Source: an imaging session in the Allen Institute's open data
# A mouse that answers with its legs: what visual cortex signals before a brake

By the rules of its task, this mouse was failing. It could earn water by licking when a flashing picture changed, and it licked in time for only 17% of the changes. But it was running at about half a metre per second, and at three changes in four it braked hard, beginning 150 ms after the new picture appeared. Most of its "misses" had been seen.

The brake gives a second, faster report of detection to set against 3,195 neurons in primary visual cortex (V1). Those neurons signalled the change before the brake began, yet the strength of their signal did not settle whether the mouse stopped. The picture that excited the most cells rarely stopped it. Between flashes, a different and mostly deeper set of cells carried the identity of the vanished picture across the blank screen, and faded when the mouse stopped running.

## The circuit and the experiment

Signals from the eye reach V1 through the thalamus. They arrive mainly in layer 4 and pass up to layers 2 and 3, which send them on to other cortical areas. Above these lies layer 1, a mesh of axons and dendrites with a few scattered inhibitory neurons.

The mouse, a six-month-old female, made the calcium indicator jGCaMP8s in neurons of all classes, tethered to ribosomes so that mainly cell bodies glow. Excitatory and inhibitory cells cannot be told apart here, though most will be excitatory. Eight planes, each 400 µm across and nominally 50 to 275 µm deep, were imaged about 11 times a second. The upper four span roughly layers 1 to 3. The lower four, apparently scanned by a second beam, probably lie deeper than listed. Their small, crowded cell bodies give way to larger, sparser ones in the last plane, so they may reach layer 4 or even 5.

The mouse, still in training, ran head-fixed on a disc. For an hour, one of eight natural pictures flashed for 250 ms, followed by 500 ms of grey, and repeated until another replaced it. A lick 150 to 750 ms after the change earned water. Nineteen changes that brought free water are not scored. Five minutes of grey screen came before and after the task, and a short film ended the session. I call the pictures A to H, in order of how often they stopped the mouse. All measurements below come from this one session.

## 1. The legs report changes that the tongue does not

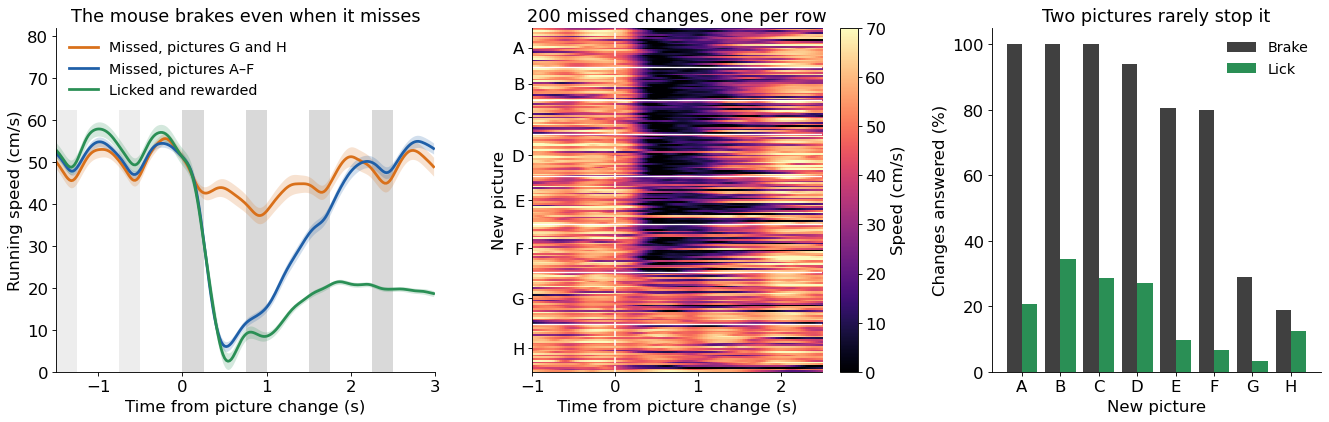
*Running speed around picture changes. Grey bars mark flashes. Right: only timely licks count.*

The mouse licked in time for 44 of 261 changes. Of the 243 changes that found it running fast, 181 (74%) made it brake, meaning that it lost more than half its speed within about half a second. Only 6% of repeated flashes did so, though speed dipped by about 9 cm/s around a typical repeat. It braked on 141 of 200 misses, typically dropping from 54 to 3 cm/s, and was back near full speed two seconds after the change.

The brake had the same timing whether or not a lick followed. Speed parted from its usual course at 150 ms and had halved by 280 ms. Successful licks came at a median of 600 ms. Some misses were simply slow licks: in 28 of the 217, the tongue arrived within a quarter of a second of the deadline. But the mouse also braked on 92 of the 143 misses with no lick for a full two seconds.

Braking held at 71–80% in every quarter of the hour, while licking came and went with the animal's readiness to lick at all. It collected 5% of changes when it had hardly licked in the previous half minute, and 25% when it had been licking often.

Mice in this task are known to slow down when they lick (Garrett et al., 2020), and licking is known to understate what a learning animal knows (Kuchibhotla et al., 2019). Here the slowing stands on its own. It may be the learned first step of a stop-and-lick sequence whose second step is still unreliable. It may instead be an innate arrest at something new, like the light-evoked arrest that V1 drives through the superior colliculus (Liang et al., 2015). One session cannot separate the two.

## 2. The cortex has the answer before the brake begins

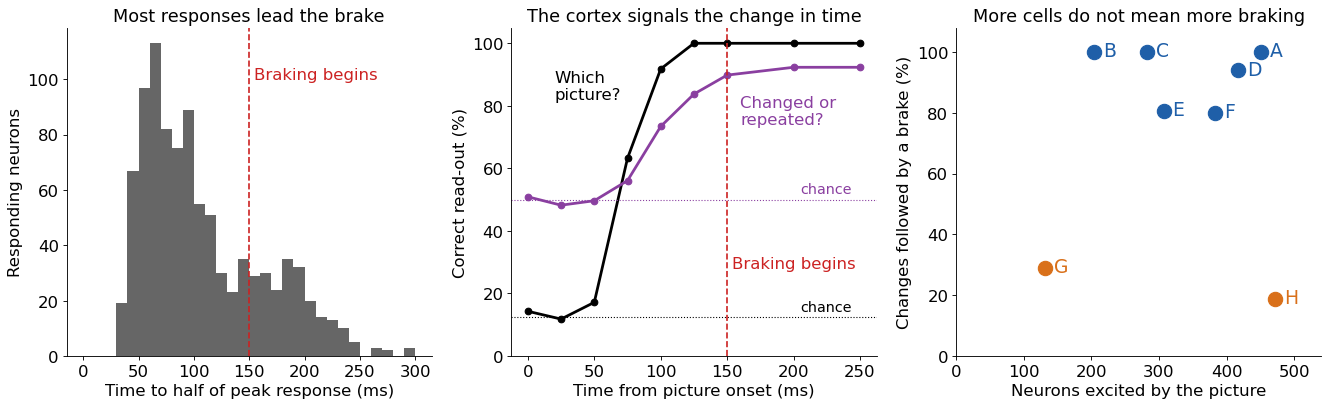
*Left and middle: cortical timing against the start of braking, with single cells timed on repeats. Right: each picture's reach in the cortex against its effect on the mouse.*

Each picture excited its own sparse set of cells, between 4% and 15% of the population. In all, 45% of neurons responded to at least one picture, and 56% of these responded to only one. Responsiveness rose from about 30% of cells at 89 µm to 74% at 275 µm, in line with a known gradient (O'Herron et al., 2020). Many of the remaining cells were waiting for a different stimulus, since at least 29% of them followed the film reliably.

For a given picture, the cells came on in a fixed order. Among 956 strong responders, the median cell reached half its peak at 92 ms on repeats. The fastest tenth did so by about 50 ms, and the slowest tenth took more than 190 ms. Each cell kept its place in independent halves of the trials (correlation 0.87). The order did not follow depth: the fastest plane was at 172 µm (64 ms) and the slowest at 232 µm (129 ms). Early cells are probably driven by the first volley from the thalamus and layer 4. Late ones may need local recurrent input, or may have to wait for early inhibition to pass.

On single held-out trials, the population identified the picture 92% of the time by 100 ms and without error by 125 ms. It distinguished a change from a repeat 73% of the time by 100 ms, 84% by 125 ms and 90% by 150 ms. So V1 is early enough to contribute to the brake, but only by some tens of milliseconds. The slow cells sped up at a change, when only 14% of strong responders reached half their peak after 150 ms, against 23% on repeats.

## 3. The strongest picture rarely stops the mouse

Braking depended on which picture arrived, with no detectable dependence on which one left. Changes to pictures A to F stopped the mouse 166 times in 180 (92%). Changes to G or H stopped it 15 times in 63 (24%), and usually produced only a slight slowing. The same pairs of pictures gave opposite results in opposite directions. Going from G or H to one of the other six caused 49 brakes in 52, and the reverse caused 11 in 54.

Such asymmetries are known in this task. They have been partly explained by a model in which a new picture is detected because it drives synapses that have not yet been depressed (Hu et al., 2021). A simple reading of that idea is that weak pictures should be the ones missed.

Picture G fits. It excited the fewest cells, 132, and the population flagged a change on only 11 of the 22 occasions when the mouse ran through it. Picture H does not fit. It excited the most cells, 472, and the population flagged 23 of the 26 changes that the mouse ran through, about as reliably as for A to F (93%). Yet H stopped the mouse only 6 times in 32. Picture B, with just 204 cells, stopped it 29 times in 29.

Response size said little about single trials. For a given picture, the responding cells were only about 6% more active in the first 150 ms when a brake followed (95% margin 7%), and no more active for H. They were about equally active whether or not a brake went on to a lick (a difference of 3%, margin 6%). Mistaken brakes at repeated pictures followed responses of ordinary size, in a mouse already slowing more than usual.

The detailed early pattern held a hint of more. It picked the braking trial from a pair 65% of the time and the licking trial 70% of the time. Both scores are marginal and were among several tests, and activity just before the change predicted braking about as well, so I would not build on them.

Whatever triggers the brake is therefore not simply adding up the activity in this patch. My guess is that it weights particular features or places in the scene, which H lacks. This patch sees only part of the screen, and H could be weak elsewhere in V1.

## 4. Layer 1 favours what is new

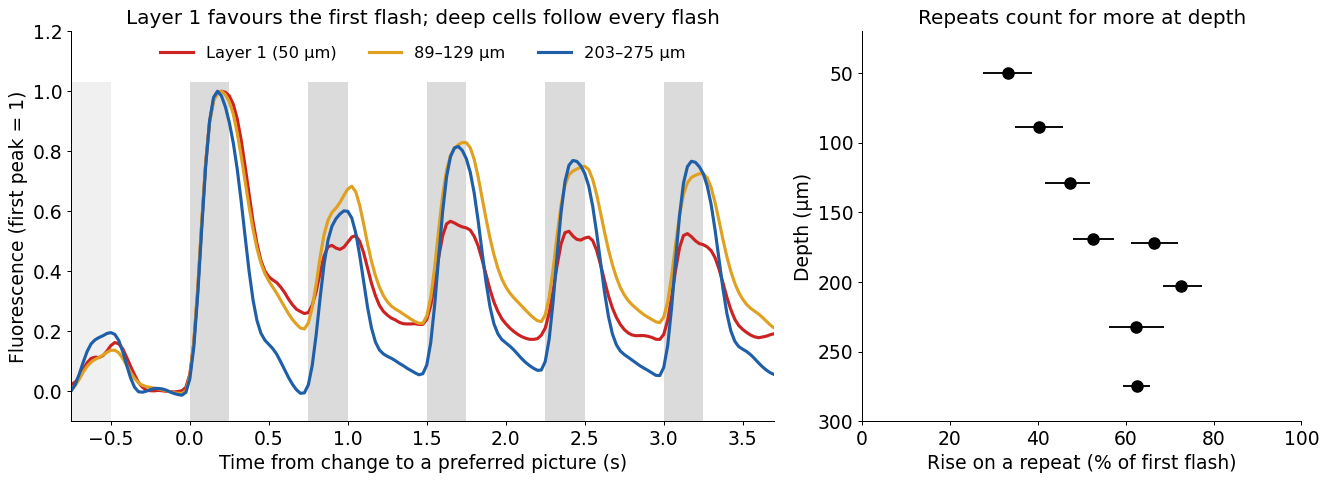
*Left: responses to a new picture and its repeats, on missed changes; the second flash usually falls during a brake. Right: the rise on late repeats relative to the first flash, with 95% intervals.*

The change signal is largely the loss of response on repetition. A repeated picture raised fluorescence only 59% as much as its first flash, and most of that loss came in a single step. The effect was ordered by depth. Repeats gave 33% of the first response in layer 1, 44% at 89–129 µm, 59% near 170 µm and 65% below 200 µm, where the trend levelled off. This ordering held in both halves of the hour, among cells of matched response size or noise, and on changes with no brake.

Part of the gradient has a plainer source. The signal in upper cells lingered through the gap, so each repeat started from a higher floor. Measured from a common floor, the four figures become 50%, 65%, 70% and 72%. Layer 1, represented by just 27 cells, adapts most on either measure. The differences beneath it are smaller, and could partly reflect how fast cells clear calcium or the switch of beam near 170 µm.

Layer 1 was also the least choosy. Of its 31 responding cells, 7 answered at least six of the eight pictures, against 27 of 1,403 responding cells below it. Broad tuning and strong adaptation together make these few cells approximate detectors of "something new". They may pool many adapting inputs through synapses that themselves depress. If they are inhibitory, as their position suggests, most changes send a pulse of inhibition to the dendritic tufts of the neurons beneath. They answered G only weakly but H strongly, so they too fail to explain the mouse's neglect of H.

## 5. Deeper cells carry the picture across the blank

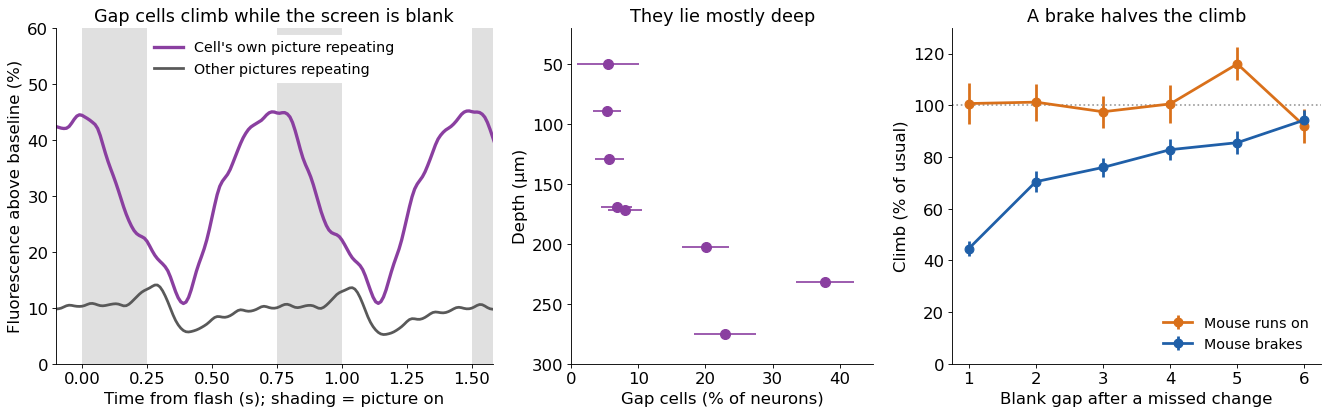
*Gap cells during steady running, their nominal depth, and their response to a brake.*

A group of 478 neurons, 15% of the total, became clearly active during the grey gap, and only after particular pictures. With the picture labels shuffled, just one cell qualified. I call them gap cells. Their signal began to climb about 140 ms after the picture disappeared, levelled off just before the next flash, and fell once it arrived. Calcium accumulates, so their firing probably peaked midway through the gap. On held-out trials the climb was 30% of baseline fluorescence after the cell's own picture and 4% after the others.

This is not the tail of an earlier response, because the signal rises, and in only 6% of cases did the same picture also excite the cell while it was on the screen. It is not a return to rest either. The cells ended the gap at 42% above baseline, compared with 13% during minutes of plain grey. The surrounding tissue showed less than a tenth of the climb.

Most gap cells (73%) served a single picture, and their climb alone identified the preceding picture 96% of the time. They were concentrated at depth, making up 6% of neurons above 200 µm, 27% below it and 38% in the plane at 232 µm, which may be layer 4. These deeper planes thus represent each picture twice, with one set of cells while it is present and another after it has gone. Cells can swap roles: 40% of gap cells were also excited by a picture on the screen, usually a different one.

Ramping between flashes is known in this task from VIP inhibitory neurons, and was reported to be rare in excitatory cells of layer 2/3 (Garrett et al., 2020). These gap cells seem too numerous to be VIP cells alone. The likeliest mechanism is a slow rebound: a picture suppresses a cell or adapts its inputs, and the grey that follows acts as a negative afterimage. In keeping with that, the climb needed no build-up. It was near full strength after the first flash of a new picture, provided the mouse kept running.

Gap cells hold what a change detector would need, a record of the last picture at the moment the next arrives. There is no sign that the mouse used it. Their level just before a change was unrelated to braking (correlation 0.07).

## 6. Both representations weaken when the mouse stops

When the mouse braked, the gap cells' next climb fell to 45% of its usual size, compared with 101% when it ran on, mostly after G or H. The climb then took about four seconds to recover, longer than the running did. The drop held when trials with the same picture were compared, and in the cells least sensitive to tissue movement. In the mouse's dozen or so spells of standing still, the climb was only 30% of normal.

Responses to the pictures themselves also fell. Relative to steady running they were 79% at 15–25 cm/s and 49% at a standstill. The flash after a brake drew 82% of the usual response, against 99% if the mouse ran on. Slow running explained most of the weakness during drinking, but not all of it. The first flash after a reward drew only 48%, at about the same speed as after an unrewarded brake. A blink could account for that.

Running is known to raise visual gain in V1, through neuromodulatory input and the release of local inhibition. That is the probable mechanism here, although arousal and eye movements cannot be separated from speed. Either way, detecting a change makes this mouse stop, and the cortex's record of the new picture weakens as it does so.

One apparent effect of braking was mostly false. About half of all cells brightened or dimmed after a brake, which looks like a widespread motor signal. But the same cells brightened or dimmed with jitter during running that was far too fast for calcium (correlation across cells 0.77). The brain evidently shifts through the focal plane when the animal stops, starting about 250 ms after the change. That shift accounted for roughly 70% of the apparent signal, and the other results here allow for it.

## 7. A blank screen barely evokes the picture groups

During the long grey periods, cells that preferred the same picture fluctuated together only faintly. With running and population-wide swings set aside, their mean correlation was 0.003, against about zero for cells preferring different pictures. This was well beyond chance, and the same before and after the task. The patterns that distinguish the eight pictures made up 0.5–0.6% of spontaneous variation, where arbitrary patterns would make up 0.2%. Weak shared wiring among similarly tuned cells would be enough to produce this. The mouse ran through most of both periods, so quiet rest is untested.

The exception was the group that preferred G, whose correlation was 0.015 before the task and 0.037 after it. Much of this came from about 20 mostly superficial cells, which correlated at about 0.25 in both periods. They ramped up between flashes and were cut short by every new picture except G, so they may be VIP cells that G fails to suppress. To them, G may look rather like no picture at all.

## What this adds up to

Within 150 ms, a small column of V1 reports which picture is present and whether it is new. Its surface favours the new, and its deeper cells follow every flash and carry a trace through the gap. Two things stood between that report and a reward. The brake was selective among pictures in a way the local response does not fully explain. And a lick followed only half of the brakes within two seconds, arriving in time for fewer than one in four. Counting rewards alone would have hidden most of what this mouse saw.

